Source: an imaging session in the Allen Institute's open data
# Inhibitory cells in a novice's visual cortex pulse with each guess and hold a motionless picture

A thirsty mouse, early in its training, has a crude way of earning water: it tries the spout every three seconds. Each try sends a wave through the inhibitory neurons of its primary visual cortex. Nothing on the screen has changed and no water has come, yet over many tries 96% of the cells take part, and the wave starts before the tongue arrives.

The habit has a useful side effect. Premature licks postpone the next event, so the same motionless stripes sometimes stand on the screen for more than a minute. A sensory circuit might be expected to stop reporting them. These cells do not. Beneath the waves they hold a pattern that identifies the stripes for as long as they are there, and after a lull their overall activity climbs as the wait drags on.

## The circuit and the experiment

Inhibitory neurons set how strongly, and when, the cortex's excitatory cells respond. Other work divides them into families. Parvalbumin cells act quickly near the cell body, somatostatin cells inhibit dendrites, VIP cells mostly inhibit other inhibitory cells, and the neurogliaform cells of layer 1 supply slow inhibition. The families, and types within them, follow arousal in different ways (Bugeon et al., 2022, Nature).

This male mouse made the calcium indicator jGCaMP8s in inhibitory neurons of all families, which cannot be told apart here. Eight planes, 37 to 312 µm deep, were imaged about 11 times a second for an hour, from layer 1 to roughly the bottom of layer 3. The account rests on 421 cell bodies, leaving out those near the edge of the field, where slow drift carried some out of view. Activity is fluorescence above baseline (ΔF/F, in percent), and changes are given in percentage points, with standard errors where shown.

The task was the first stage of the Allen Institute's change-detection training (Garrett et al., 2020, eLife). A stationary grating stayed on the screen and occasionally turned by 90°, 230 times in all. A lick 0.15 to 1 s later earned water, and 16 changes brought a free drop. There were four gratings, two of each orientation. I call the orientations horizontal and vertical by the usual display convention, and assume that the two versions of each differ in where the light and dark bars fall.

For the first 35 minutes the mouse made short lick bouts a median of 3.1 s apart, aborting 586 of 670 trials. It caught 65 of 72 changes (90%), but its rhythm alone would have caught about 69%. It did also use its eyes: when it had not licked by 0.3 s after a change, it licked in the next 0.3 s on 74% of trials, against 30% expected from the rhythm. It then worked in spells, and after minute 47 it earned nothing and ignored even free water. It fidgeted on its wheel but almost never ran.

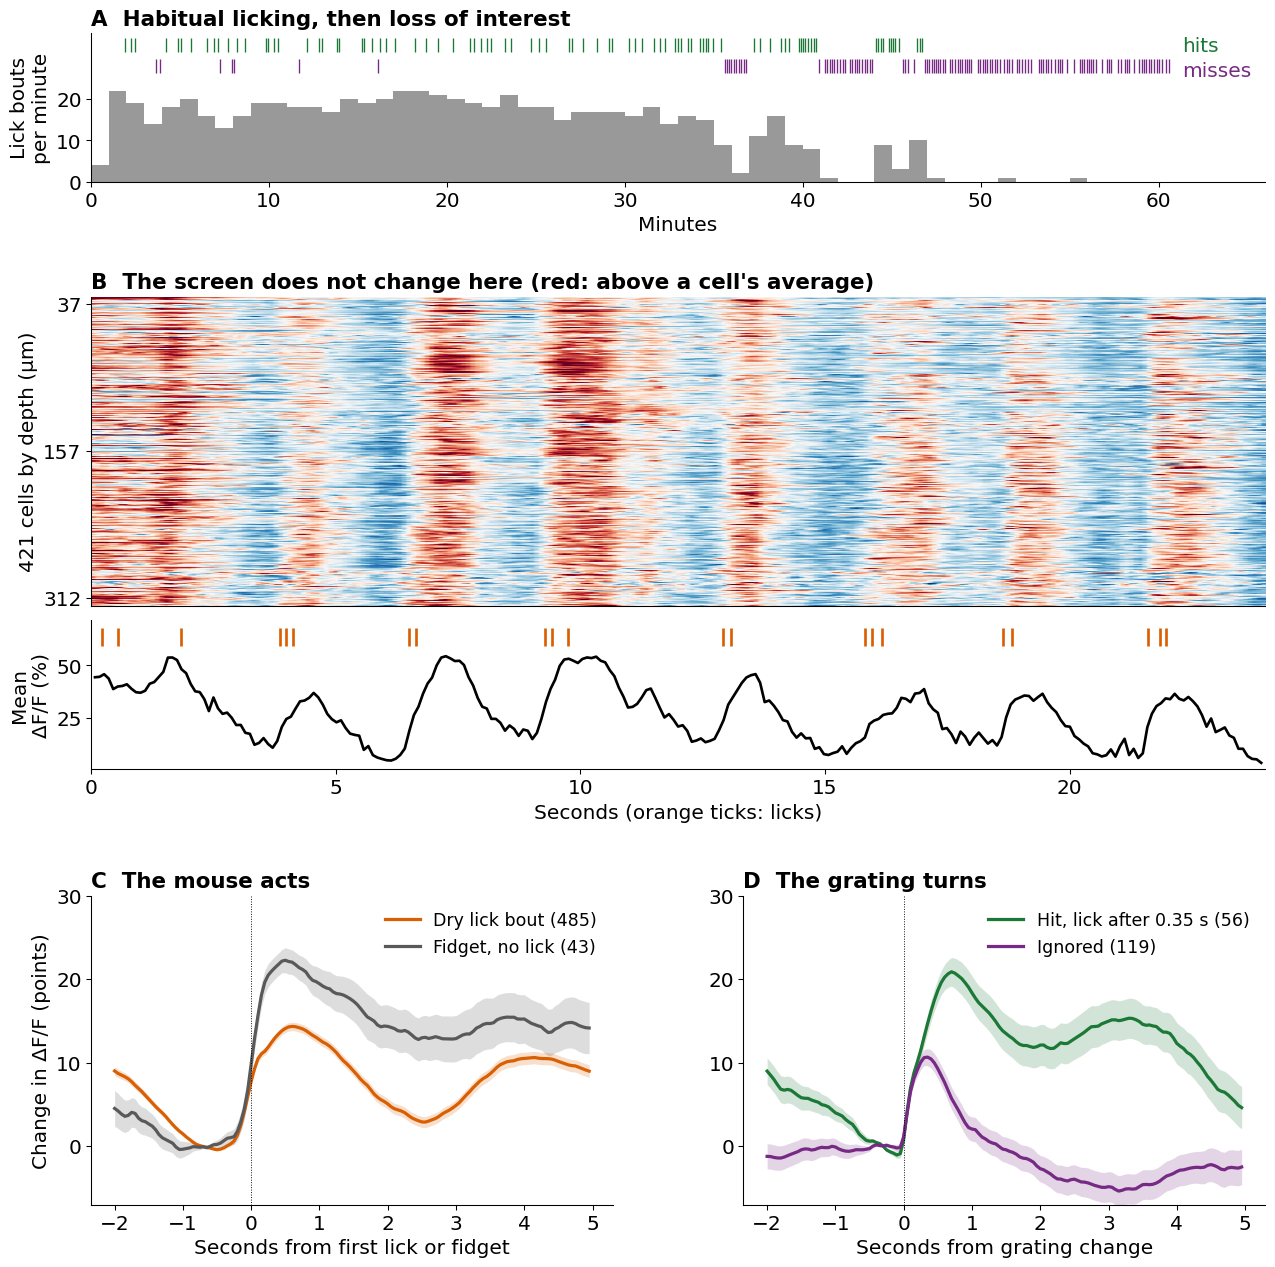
## 1. Almost every cell joins a wave when the mouse acts

Panel B shows a clear stretch of the pulsing. Across 485 dry lick bouts, well away from any change or reward, 404 of the 421 cells became more active than at shuffled times and 5 became less active. At least 92% took part at every depth. The population began to rise about 0.2 s before the first lick, together with a small twitch of the wheel, and peaked about 0.6 s after it.

The wave averaged 13.0 ± 0.5 points. For comparison, a turn of the whole grating that the mouse ignored gave 8.9 ± 1.0. The comparison flatters the lick somewhat, because each wave starts from the trough left by the last. The rise was 5.7 points after the shortest pauses and 17.1 after the longest.

The cells seem to mark the start of an action more than its amount. After pauses of at least 2 s, a lone lick gave 10.5 points, two licks 14.9 and five or more only 15.7. These waves grew only weakly with the rise in wheel movement (rank correlation 0.16). Nor was licking needed. Forty-three fidgets without it, nearly all late in the hour, produced a larger wave, 20.8 points, with much the same distribution over cells (correlation 0.79 with the lick pattern, against 0.42 with the pattern for a grating change).

Movement of the brain under the microscope should brighten some cells and dim others, so it explains a one-way wave poorly. Glow from surrounding fibres is not sufficient either: with that background subtracted in full, the wave was a third smaller, but 368 cells still rose and only 30 fell.

The likely source is a broadcast signal of movement and arousal. Cholinergic and noradrenergic axons carry such a signal across the cortex (Collins et al., 2023, eLife), and frontal axons in visual layer 1 are active with licking (Broom et al., 2022, Cell Reports). Whichever route is responsible, the familiar scheme in which VIP cells switch on and somatostatin cells switch off does not describe this event. Hardly any cell switches off.

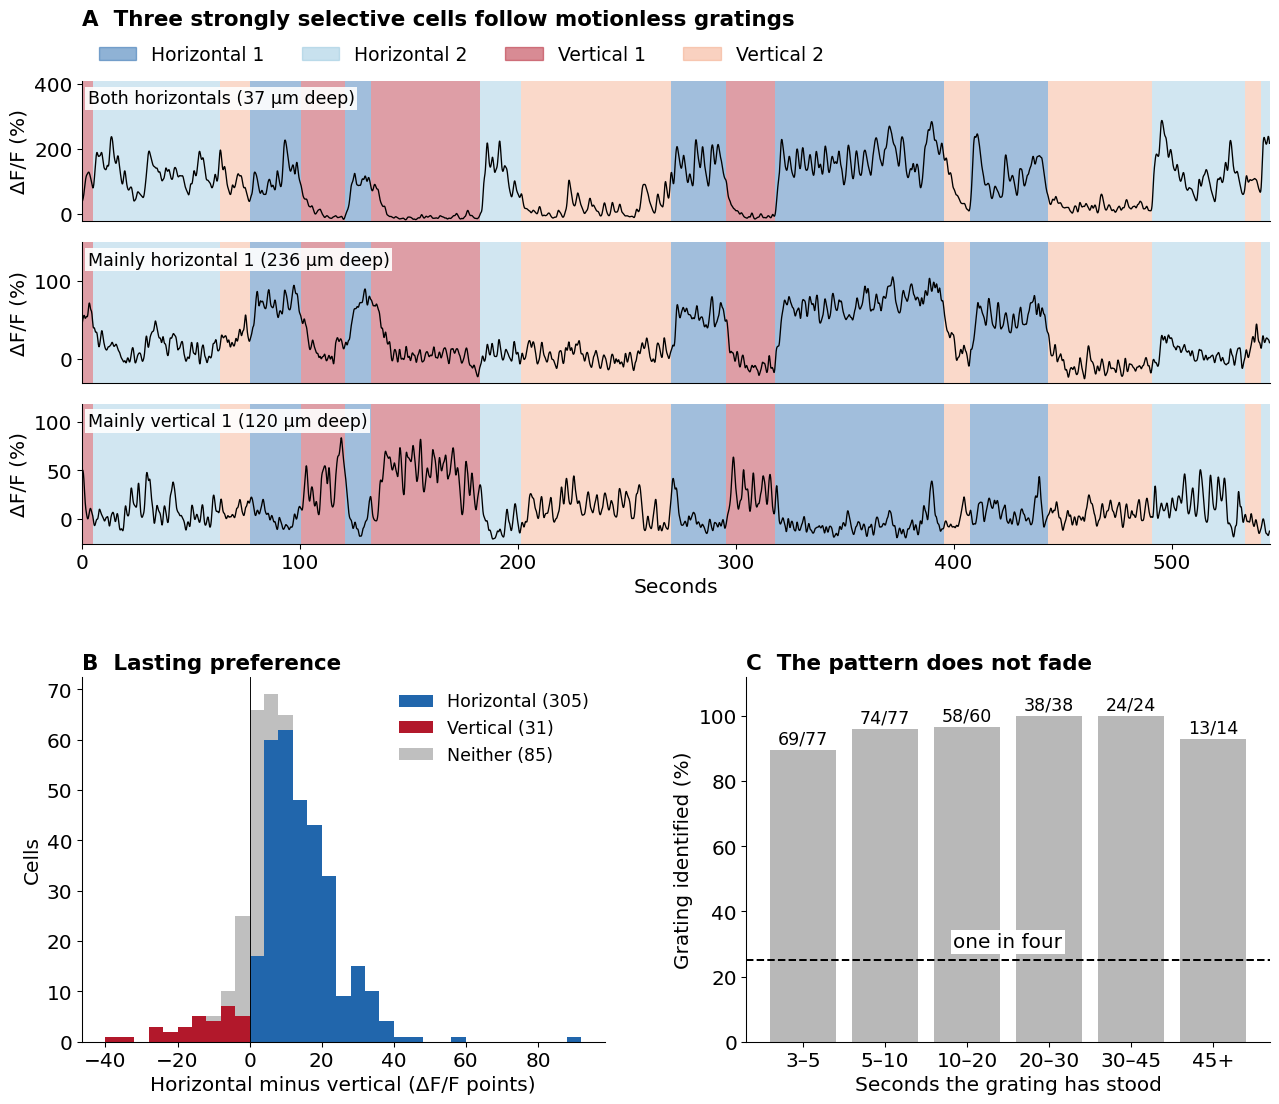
## 2. The cells report a motionless grating for as long as it stands

During the licking period a grating stood for a median of 20 s and at most 78 s. Some cells held a plateau throughout, with the lick waves riding on top (panel A).

The population pattern was specific and durable. A classifier trained on the last 25 minutes, when the mouse was losing interest, named which of the four gratings was showing in 75 of 77 earlier periods. It was right in all 24 cases when the grating had stood for 30 to 45 s, and in 13 of 14 beyond that. In the long waits, the difference between the patterns for the two orientations was no smaller after 30 s than at 5 to 10 s.

The cells knew more than orientation. Of the 421, 287 (68%) distinguished the two versions of at least one orientation, a difference the task never asked about. The 49 cells that most strongly favoured the first horizontal grating over the second lay mostly at intermediate depths: 18 at 236 µm, and hardly any in the top or bottom plane. Such cells probably receive steady input that depends on whether a light or dark bar covers their patch of the visual field.

Eye movements accompanying each lick could keep refreshing the image. In keeping with this, the lick wave depended on the picture. Horizontal-preferring cells rose by 16.2 points over horizontal stripes and 11.1 over vertical ones. Vertical-preferring cells did the reverse, 8.7 and 14.1. But an arousal signal that multiplies visual drive would do the same, and the grating was also identified in 73 of 76 periods when the wheel was nearly still. The pattern therefore does not need overt body movement. Whether it needs eye movement is unknown.

## 3. One orientation keeps most cells more active

Once the first three seconds after a change had passed, 305 cells (72%) were more active under horizontal stripes and only 31 (7%) under vertical ones. Mean activity was 29% against 20%. Horizontal-preferring cells were the majority at every depth. The vertical minority was largest in the deepest plane, at 22%.

The mouse licked about equally often under the two orientations (0.67 and 0.70 licks per second). The gap persisted with the wheel still (19% against 12%) and with the background fully subtracted (278 cells against 48). Each cell's preference was stable between the licking period and the rest of the hour (correlation 0.87).

Inhibitory cells that pool many excitatory neighbours should inherit any bias those neighbours share, and that is my best guess at the mechanism. With only four gratings, however, a true orientation bias cannot be separated from the way these particular bars fell on this patch of the visual map. In either case, one of the task's two changes raises sustained inhibitory activity and the other lowers it.

## 4. A change excites most cells, whether or not the mouse answers

On 119 changes that drew no lick and no water, 312 cells (74%) were excited within 0.7 s and only 11 were suppressed. Sham changes, with the grating left in place, moved no cell detectably, though there were only 22.

After these ignored changes, suppression came later and depended on direction. Two to four seconds after a turn to vertical, 292 cells had fallen below their earlier level and 17 were above it. After a turn to horizontal, about 50 had fallen and 100 to 150 had risen. Most suppressed cells were therefore probably losing their preferred stimulus. Averaging the two directions left a small undershoot of 3.9 ± 1.5 points, also present in stillness. After hits, by contrast, the population stayed about 14 points up.

The first response depended little on the mouse's decision (first figure, panel D). From 50 to 200 ms, cells rose by 7.4 ± 0.7 points on hits where the lick came later, and by 6.8 ± 0.6 on ignored changes, though these fell mostly late in the hour and started from a level 11 points higher. The patterns across cells were almost identical (correlation 0.93). In the stretch where hits and misses were interleaved, hits were ahead (8.6 against 5.9), a difference of borderline reliability. The mouse that gave up was still receiving the change in its visual cortex.

Between 0.4 and 1 s the two outcomes parted, with rises of 19.5 points against 6.0. It is tempting to call this a reward response, which VIP cells are known to have (Szadai et al., 2022, eLife). Yet an ignored change plus an ordinary dry lick wave already adds up to 16.0. Only a second hump, near 3 s, lies far beyond that sum. It follows drinking, and could reflect either the water or the movements that end a drink.

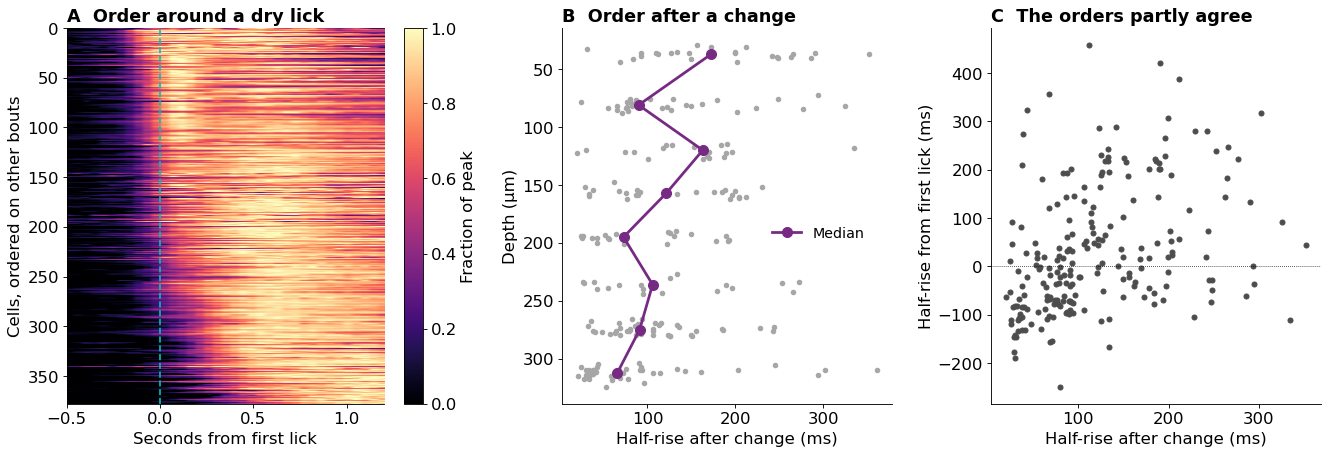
## 5. Cells rise in a repeatable order

After an ignored change, the middle 80% of 226 strongly responding cells reached half their peak between about 35 and 230 ms. The order repeated in separate sets of trials (rank correlation 0.69). The earliest of these times are too short for a visual response, so the clocks are probably offset by a few tens of milliseconds.

The deepest cells were among the first, with a median of 66 ms, and the shallowest, in layer 1, trailed at 173 ms. The direction fits excitation arriving from the thalamus in the middle layers, but a tenth of a second is far too long for travel across a few synapses. Most of the gap lies in how quickly the signal builds, for the two planes began to rise only about 35 ms apart. Nor was it a smooth ascent. Cells at 81 µm were early (90 ms), and every plane held both fast and slow cells, which suggests that cell type matters as well as position.

The lick wave also had a stable order (0.86 between early and late bouts). The middle 80% of 378 cells reached half their peak between 110 ms before the first lick and 250 ms after it. The earliest gave a brief burst, and the rest a broader swell (panel A).

Unexpectedly, the two orders were related. Cells that answered the screen early also tended to lead the lick (rank correlation 0.46, 216 cells). This survived allowance for how sluggish each cell's calcium signal was (0.48) and weakened somewhat with full background subtraction (0.36). The two events may enter partly through the same fast-responding cells, plausibly parvalbumin cells. Alternatively, the front of the lick wave may itself be visual, caused by an eye movement or blink.

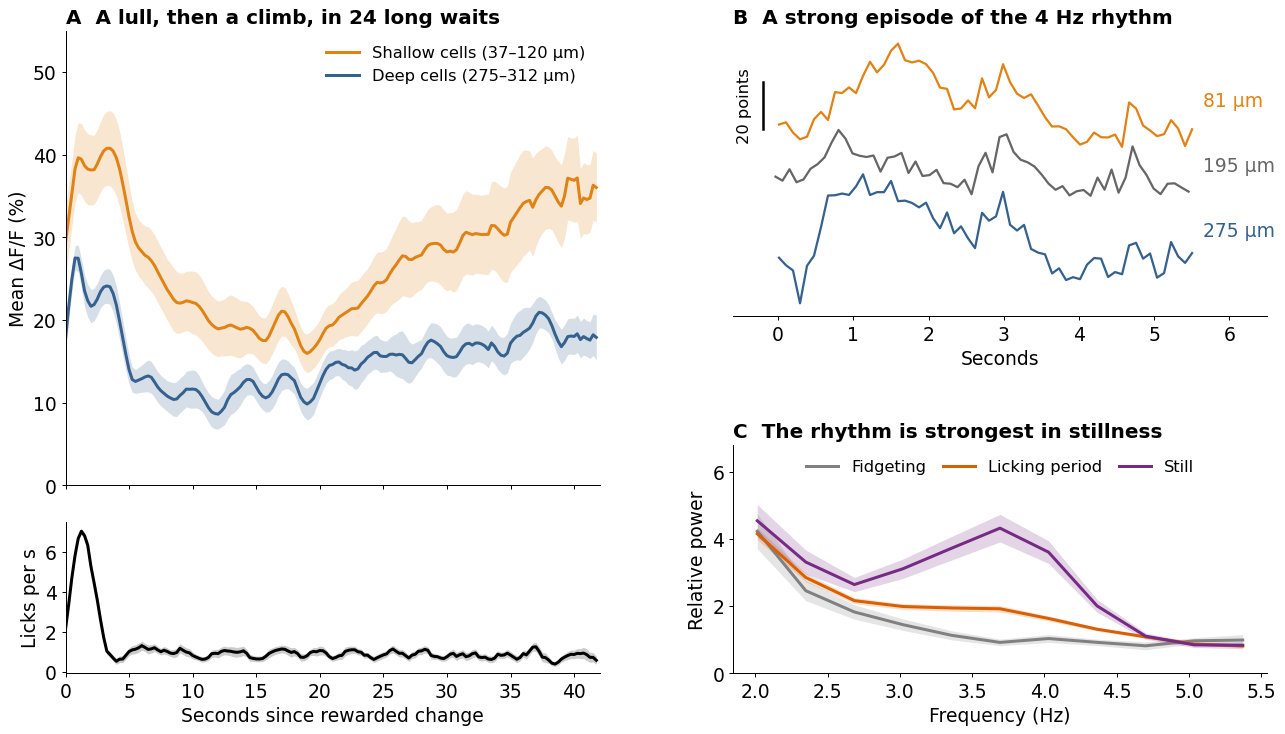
## 6. Activity climbs during a long wait

In the 24 waits that lasted more than 30 s after a reward, the population first sank into a lull and then climbed. Mean activity was 16.6% at 8 to 18 s and 25.6% at 25 to 45 s, just above the licking period's average of 24%, so much of the climb is recovery from the lull. Activity rose in 22 of the 24 waits, under both orientations, with 240 cells rising and 12 falling. Shallow cells gained about twice as many points as deep ones (10.8 against 5.6), though the proportional gain was similar.

Measured behaviour did not climb with it. The mouse licked 0.91 times a second in the lull and 0.84 later, and its wheel movement did not change reliably. Slow drift is unlikely, because a rise this large appeared in under 1% of comparisons with shifted reward times. The climb began only after about 20 s.

My guess is that a reward briefly calms the animal and that arousal rebuilds as attempts keep failing. There is a sensory alternative, since some visual cortical interneurons grow more responsive during prolonged stimulation (Heintz et al., 2022, Nature Communications). Each of these waits began with both a reward and a new grating, so this session cannot choose between the two.

## 7. The previous grating leaves only a faint trace

A long look at one grating might be expected to enlarge the response to the next. It did not. During the licking period, a change and the lick that usually followed raised activity by 16.4 ± 1.7 points after waits under 13 s and by 15.2 ± 1.6 after waits over 30 s. The rise before the lick was also equal, about 7 points. Almost no wait was much shorter than 7 s, so faster adaptation would have been missed.

The old grating's pattern lingered in the fluorescence, at 32% of its strength after 1.5 s and 8% after 3.5 s. This looks like calcium clearing slowly, because in estimated spiking the pattern was gone within about half a second.

Something outlasted the calcium, however. Which version had been showing could be read at 4 to 6 s on 77% of trials, where chance is 50%. At 8 to 12 s it could still be read on about two thirds of 76 trials, from estimated spiking as well as fluorescence. This late trace tended to be a negative of the old pattern, at a tenth to a fifth of its strength, although its sign is less certain than its presence. Adaptation in these cells or their inputs could leave such an after-image.

## 8. A faster rhythm grows when the mouse sits still

Late in the session, during stillness, the population fluctuated at about 3.7 Hz (last figure, panels B and C). Power near that frequency was 3.4 times that during fidgeting and twice that during the licking period. At least two thirds of cells followed the rhythm more closely than chance, nearly all rising and falling together. Strong followers made up over a third of cells at 275 to 312 µm, 2% at 120 to 157 µm and about a sixth in the top two planes.

The surrounding fibres carried the rhythm too, with a similar profile over depth. Subtracting their glow in full nearly halved its size in the cell bodies and cut the deep strong followers to 13%, although most cells still followed it.

A faster heartbeat can masquerade as a slow rhythm in a scanning microscope. Here, planes scanned 70 ms apart differed by a quarter of a cycle, just as a true 3.7 Hz rhythm requires. Motion from breathing is harder to exclude, but it should not move nearly all cells in the same direction.

Electrodes in mouse visual cortex reveal a 3 to 6 Hz rhythm that appears in immobility, vanishes with movement and is strongest in layer 4. It has been proposed as a counterpart of the primate alpha rhythm (Senzai et al., 2019, Neuron). This is probably the same rhythm, seen in inhibitory cells and their fibres and persisting with a grating on the screen.

## What this session adds

In this one mouse, on one day, the same inhibitory cells carried a steady report of the picture, a brief response to its change, a pulse at each attempt to act and a slow rise with waiting. From trough to crest, the pulse was at least as large as the response to the visual event the mouse was supposed to detect. Excitatory cells, the pupil and eye position were not measured, so it is unknown whether the pulse dampens the cortex or merely keeps pace with a matching surge of excitation.

The session also makes a prediction. As a mouse learns to stop guessing, these three-second waves should thin out. Its inhibitory activity would then look very different, even if no synapse in its visual cortex had changed.

